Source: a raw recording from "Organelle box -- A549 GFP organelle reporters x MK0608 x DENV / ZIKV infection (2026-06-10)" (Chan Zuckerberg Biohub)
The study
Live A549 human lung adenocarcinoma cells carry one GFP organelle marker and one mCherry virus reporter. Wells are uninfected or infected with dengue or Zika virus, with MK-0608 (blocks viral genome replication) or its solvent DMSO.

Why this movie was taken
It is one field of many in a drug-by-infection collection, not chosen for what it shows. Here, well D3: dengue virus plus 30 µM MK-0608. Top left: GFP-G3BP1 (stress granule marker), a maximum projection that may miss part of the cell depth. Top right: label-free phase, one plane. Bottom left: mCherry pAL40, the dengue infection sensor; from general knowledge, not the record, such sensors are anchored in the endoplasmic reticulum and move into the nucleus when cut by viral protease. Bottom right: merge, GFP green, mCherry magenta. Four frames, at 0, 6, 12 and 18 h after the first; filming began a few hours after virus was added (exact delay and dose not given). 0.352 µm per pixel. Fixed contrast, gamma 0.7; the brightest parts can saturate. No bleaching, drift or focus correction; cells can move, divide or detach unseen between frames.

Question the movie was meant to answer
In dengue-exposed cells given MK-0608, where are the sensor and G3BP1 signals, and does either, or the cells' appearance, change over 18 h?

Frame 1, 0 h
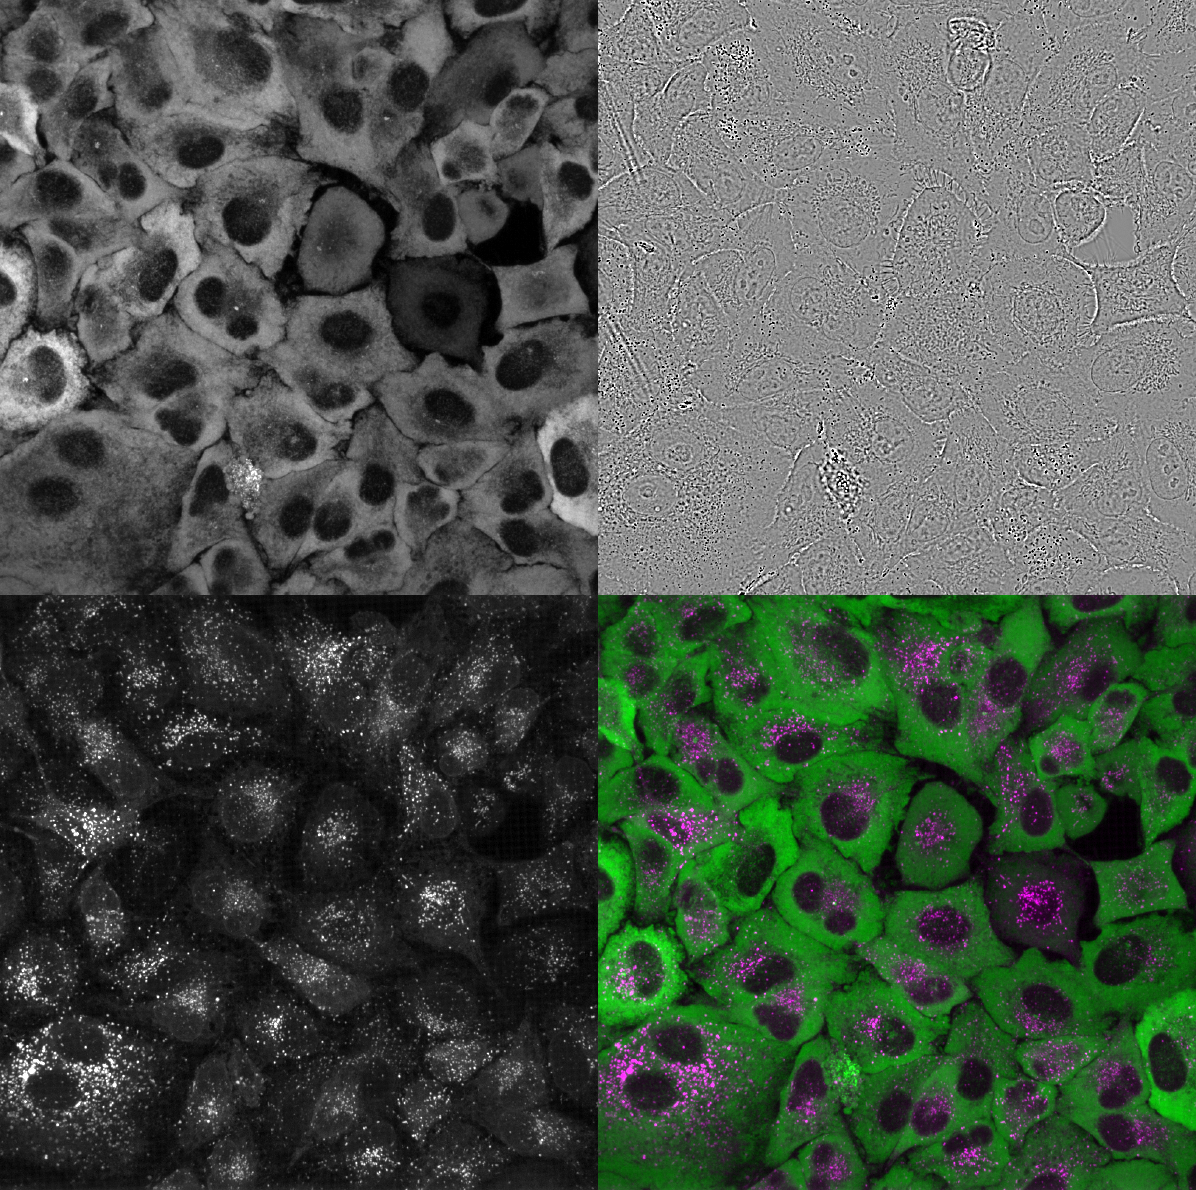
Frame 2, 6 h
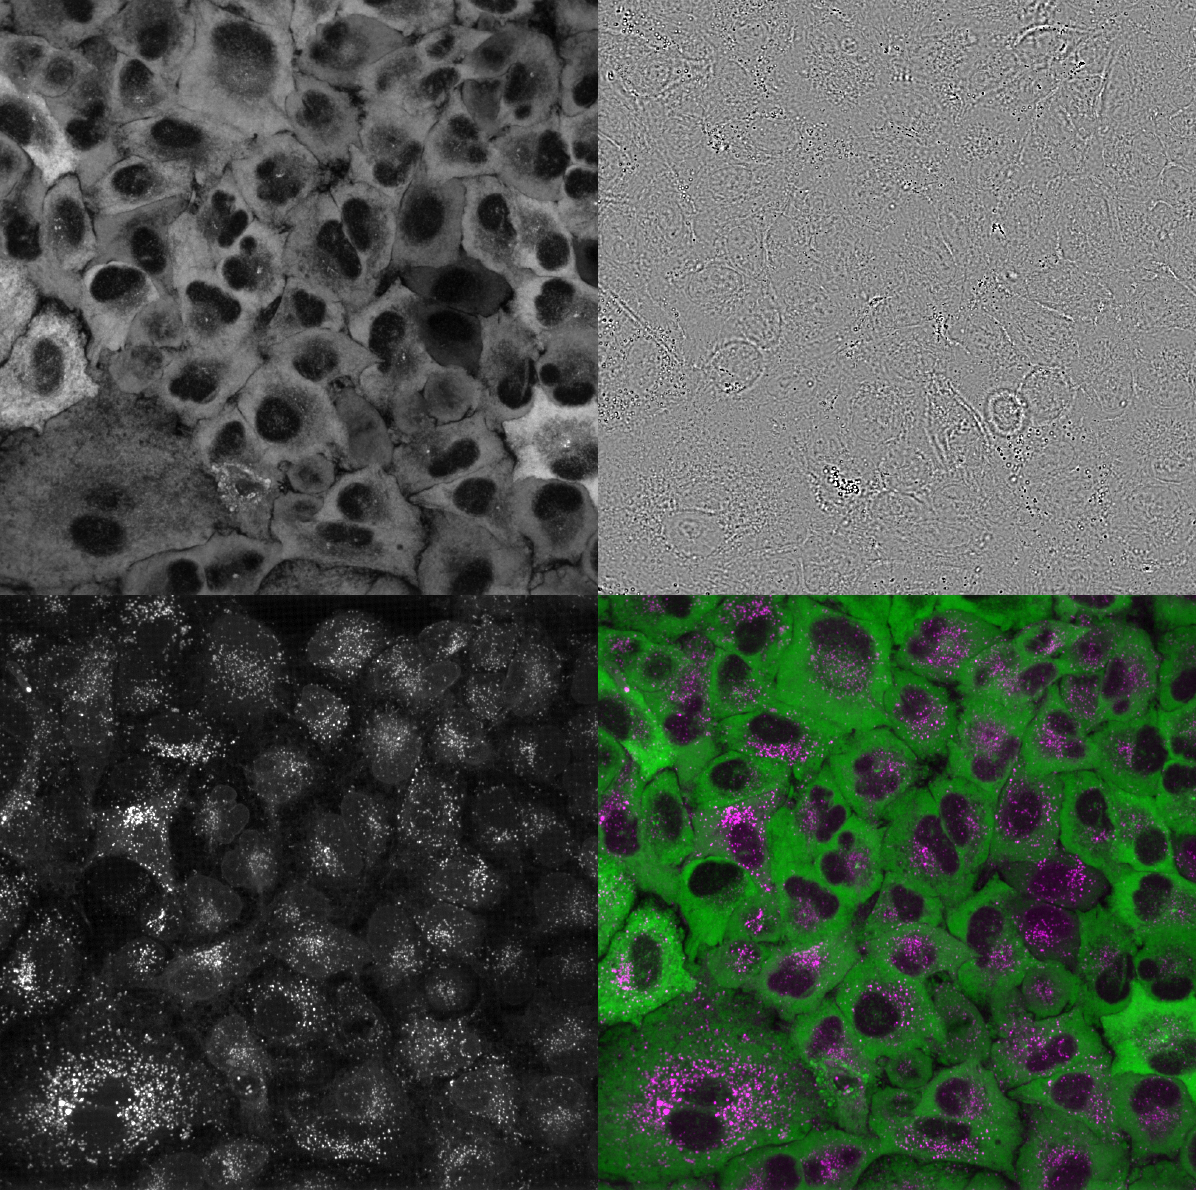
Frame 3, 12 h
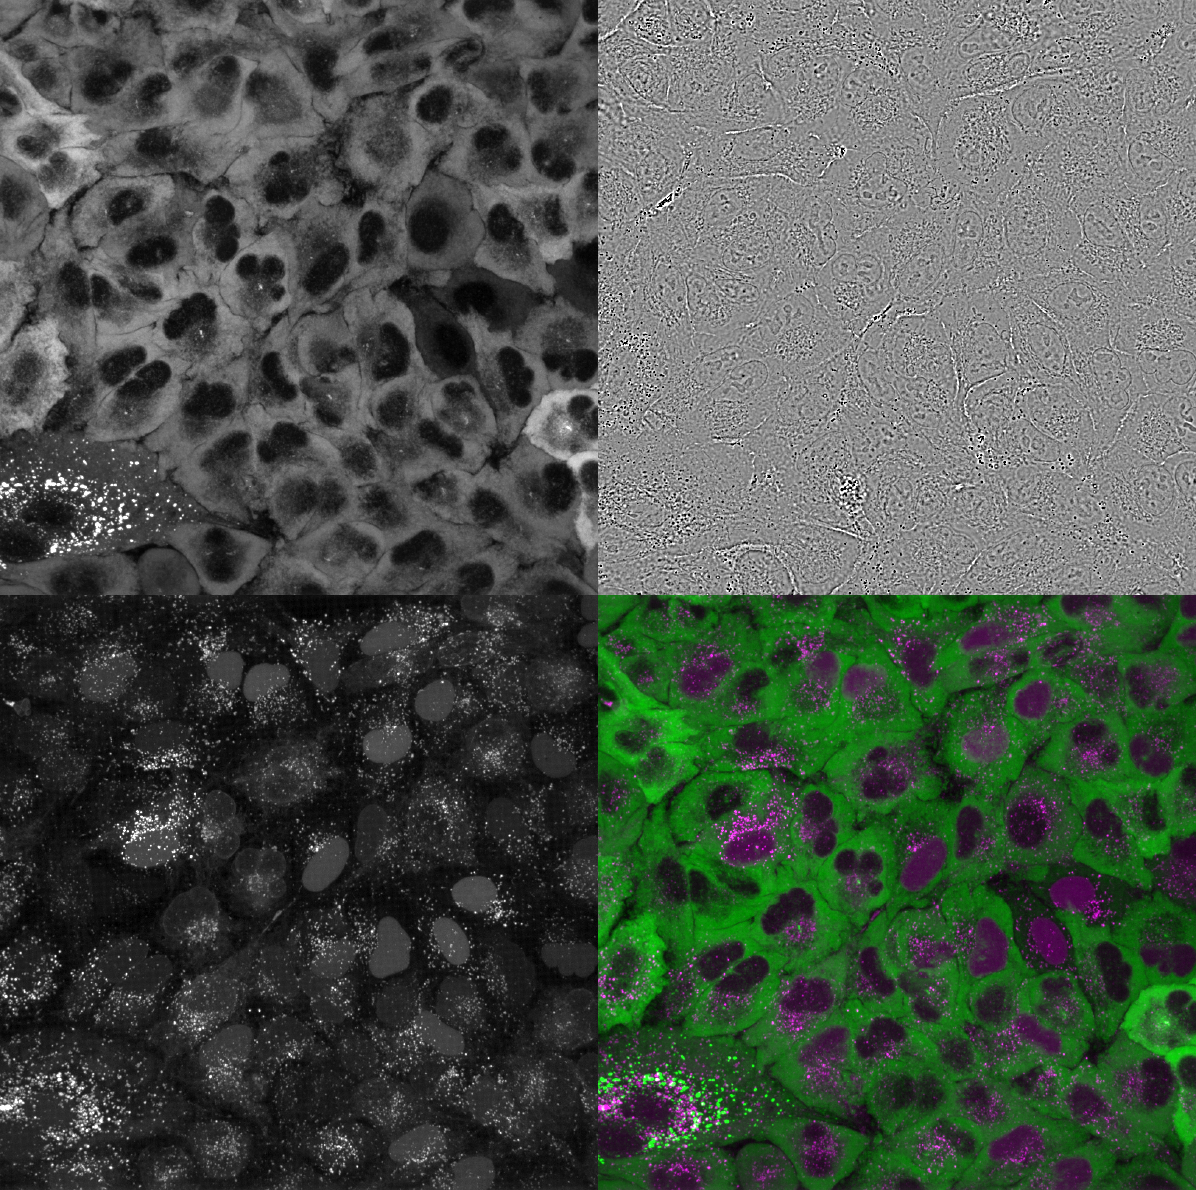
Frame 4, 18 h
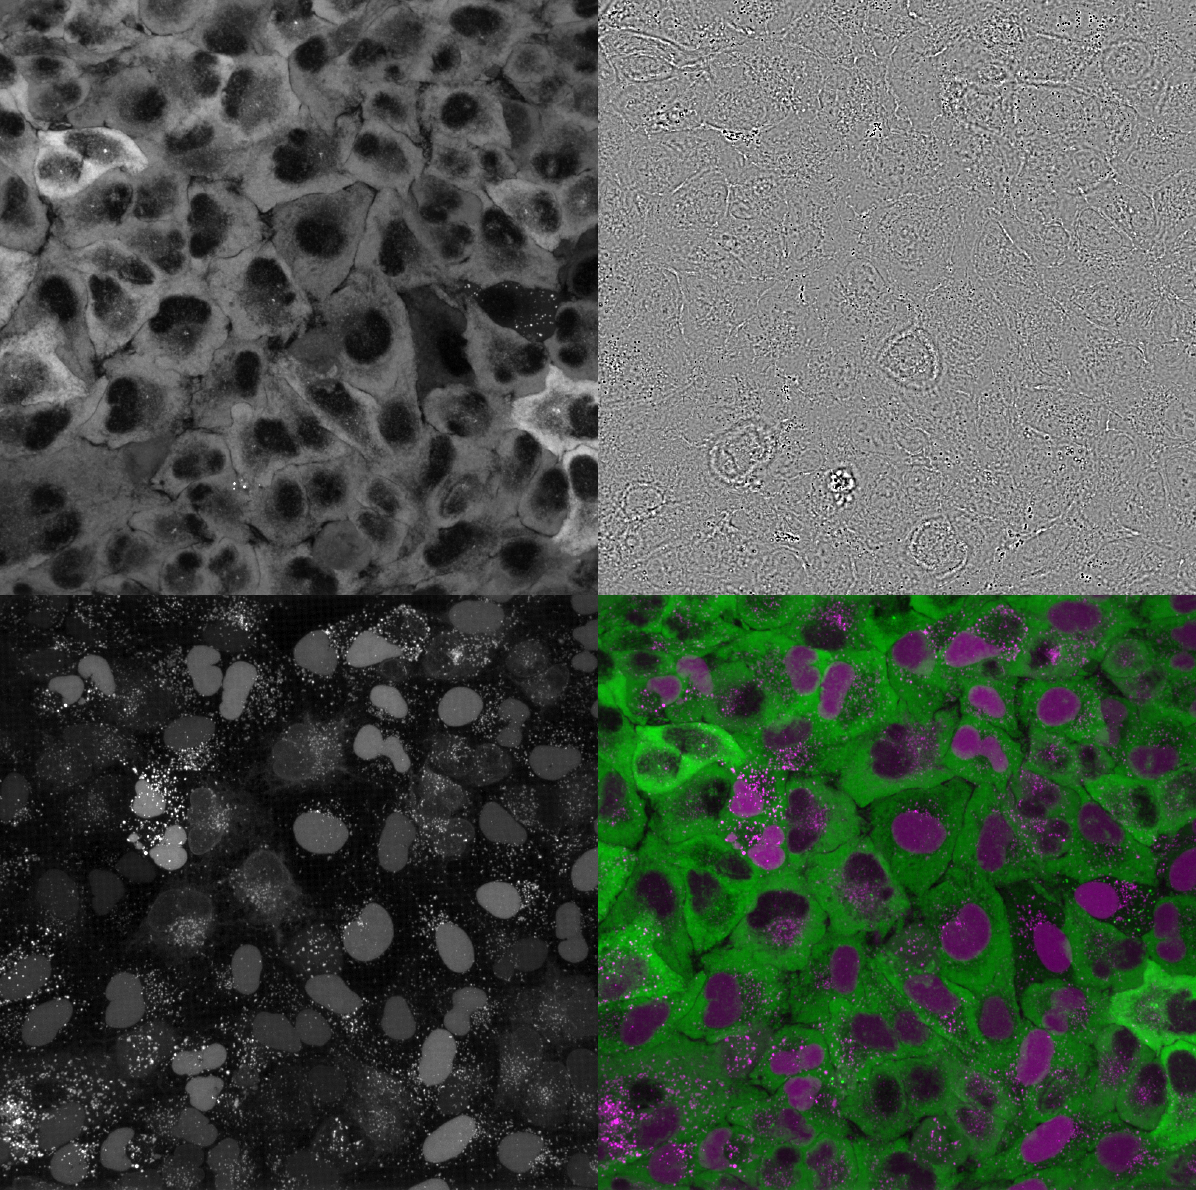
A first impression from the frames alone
A giant cell condenses G3BP1 into many granules with little nuclear sensor, and no granules remain there six hours later. Frames: G3BP1 is diffuse in the giant at 6 h. At 12 h it forms many bright bodies around the nuclei, the cytoplasm between them is dimmer and the cell edge has pulled back. At 18 h G3BP1 is diffuse in that place. Nuclear sensor is at most weak at 12 h, while clear sensor-positive cells keep G3BP1 diffuse. Established: stress granules form when translation stalls and dissolve when it restarts. Inference: this may be a reversible translational shutdown before or without strong viral protease activity, for example RNA sensing through PKR or stress specific to a polyploid cell. Cell identity at 18 h is uncertain, so death or replacement is an alternative to dissolution.

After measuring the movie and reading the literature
G3BP1 granules fill one giant dengue-exposed cell
In a dengue-exposed, drug-treated layer one giant cell gathered the stress-granule protein G3BP1 into many dots by 12 hours, and in one other cell, recognised only by its brightness and neighbours, such dots seemed to appear, vanish and return; the cause was not tested.

What fails comes first. Dissolution of granules in the giant cell is not shown, its nuclear sensor is not low, and no test here can tell why granules formed.

The assembly is real. Stress granules gather G3BP1 when protein synthesis stalls and dissolve when it resumes (established). One binucleate giant, in a frame with about 76 segmented nuclei, is diffuse at 0 and 6 h and has 234 bodies at 12 h, while G3BP1 between them drops by about a quarter. Neighbours stay diffuse, so focus or gain cannot be the cause. The bodies hold 30% of the projected signal, but maximum projection favours small bright objects and mean projected GFP in the cell rose, so that is not a fraction of the protein.

At 12 h both nuclei are at or just above the field's median sensor level. At 18 h two whole nuclei in that place differ more than fourfold and are probably two cells; the giant may be mostly outside the field.

The better evidence for reversal is one cell in D3_8, followed only by its high G3BP1 and its place beside a dim clone. It has 9, 118, 7 and 74 bodies at the four times; at 12 h two bright cells stand there and at 18 h one of two is granular. This is one lineage, inferred, in one of the brightest cells, where overexpression may help granules form. Its granular cell at 18 h has a sensor-positive nucleus, which speaks against granules needing an absence of protease activity.

Among the movies opened besides the main one, granules recur in 2 of 3 infected fields and 0 of 2 uninfected ones. The infected DMSO field shows the drug is not required, but its cases are weak: the automatic counter scores them no higher than uninfected DMSO, and two of those cells seem to lack the sensor, so their infection is unknown. With one well per condition, infection and well are confounded. A giant in that DMSO field also shows granules at 12 h only, so a giant-cell effect remains possible, although the giants in one uninfected field stay diffuse.

I favour sporadic virus-associated stress granules, at about 55%. PKR is only a candidate: in A549 cells dengue-4 triggers PKR-dependent eIF2alpha phosphorylation after 12 h. The nearest paper opened, Roth 2017, says dengue induced few, sporadically oscillating granules in Huh7 cells, although none were seen in its own dengue-infected Huh7 cells. What remains new is the setting: A549 cells, a replication inhibitor and a paired sensor, in very few cells. The record has no paper. Frequent imaging with a tracer, a second marker and PKR-knockout cells would decide.

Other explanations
A) The giant left the field or was overgrown by 18 h: 45-50%. For: mismatched nuclei, shifted vesicle cloud. Against: vesicle cloud and diffuse cytoplasm remain in part. Concerns only the giant's loss.
B) Stress of large or polyploid cells without virus: about 15-20%. For: a binucleate giant in C3_3 has fine granules at 12 h and none visible at 18 h, when it too has shifted to the edge. Against: the giants visible in one uninfected field stay diffuse; a smaller C3_3 cell also has granules.
C) MK-0608 toxicity: about 7%. Against: none in the one uninfected drug field opened; granules in infected DMSO.
D) GFP-G3BP1 overexpression: about 5% for the giant, which is dimmer than the reference before granules (0.155 against 0.18-0.20), but perhaps 20% for the D3_8 cell, which is about twice as bright (0.376).
E) RNase L-dependent bodies instead of stress granules: about 10%; not separable here.
F) Optical artefact as the whole cause: under 3%. Maximum projection can inflate the bodies and their share but cannot make them in one cell only; depth missed by the projection could contribute to apparent loss.

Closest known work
NEAREST OPENED: PMC5225315 (Roth 2017; passages). It states that DENV infection of Huh7 cells was previously found to induce 'few sporadically oscillating SGs', found none in its own DENV-infected Huh7 cells, and reports that infection suppresses induced SGs. Same: rare, reversible granules in dengue-infected cells. Different: Huh7 cells; no MK-0608 or protease sensor in the passages read.
PMC3873964 (Ruggieri 2012, source of that statement): tried, not in the open collection; known here only through its title and Roth.
PMC10653888 (opened, passages): A549; DENV4 and ZIKV cause PKR-dependent, interferon-independent eIF2alpha phosphorylation after 12 h, peaking at 24 h. Same cell line and a possible trigger; no granule dynamics in the passages read.
PMC8857493 (abstract only): flavivirus, Japanese encephalitis virus, uses VCP-NPL4 to disassemble SGs.
PMC6613768 (abstract only): ZIKV disrupts arsenite-induced SGs.
PMC13426940 (abstract only): separates SGs from RNase L-dependent bodies, with adenovirus.
LEFT AS NEW: only the setting (A549, MK-0608, paired sensor), from a few cells.

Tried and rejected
Drift: GFP-panel shifts up to about 9 px, which cannot make granules. Bleed-through: weak correlation, though overlap is twice chance. Automatic granule counts across movies: the counter fires on debris and perinuclear spots (12-16 in the main movie at 0 h, 13 in D3_3, 14-16 in C3_3 at 0-6 h, 10-11 in uninfected DMSO), so only the main movie at 12 h and D3_8 at 6 and 18 h stand out by number; C3_3 rests on images. One D3_8 nucleus sample at 12 h (0.361) probably hit vesicles and was not used. Smaller D3_8 clusters (14 at 6 h, 17 at 18 h) were not inspected singly. Masks were hand-drawn. NOT RUN: cell tracking (impossible at 6 h steps without a tracer), second marker, translation or PKR tests, other wells.

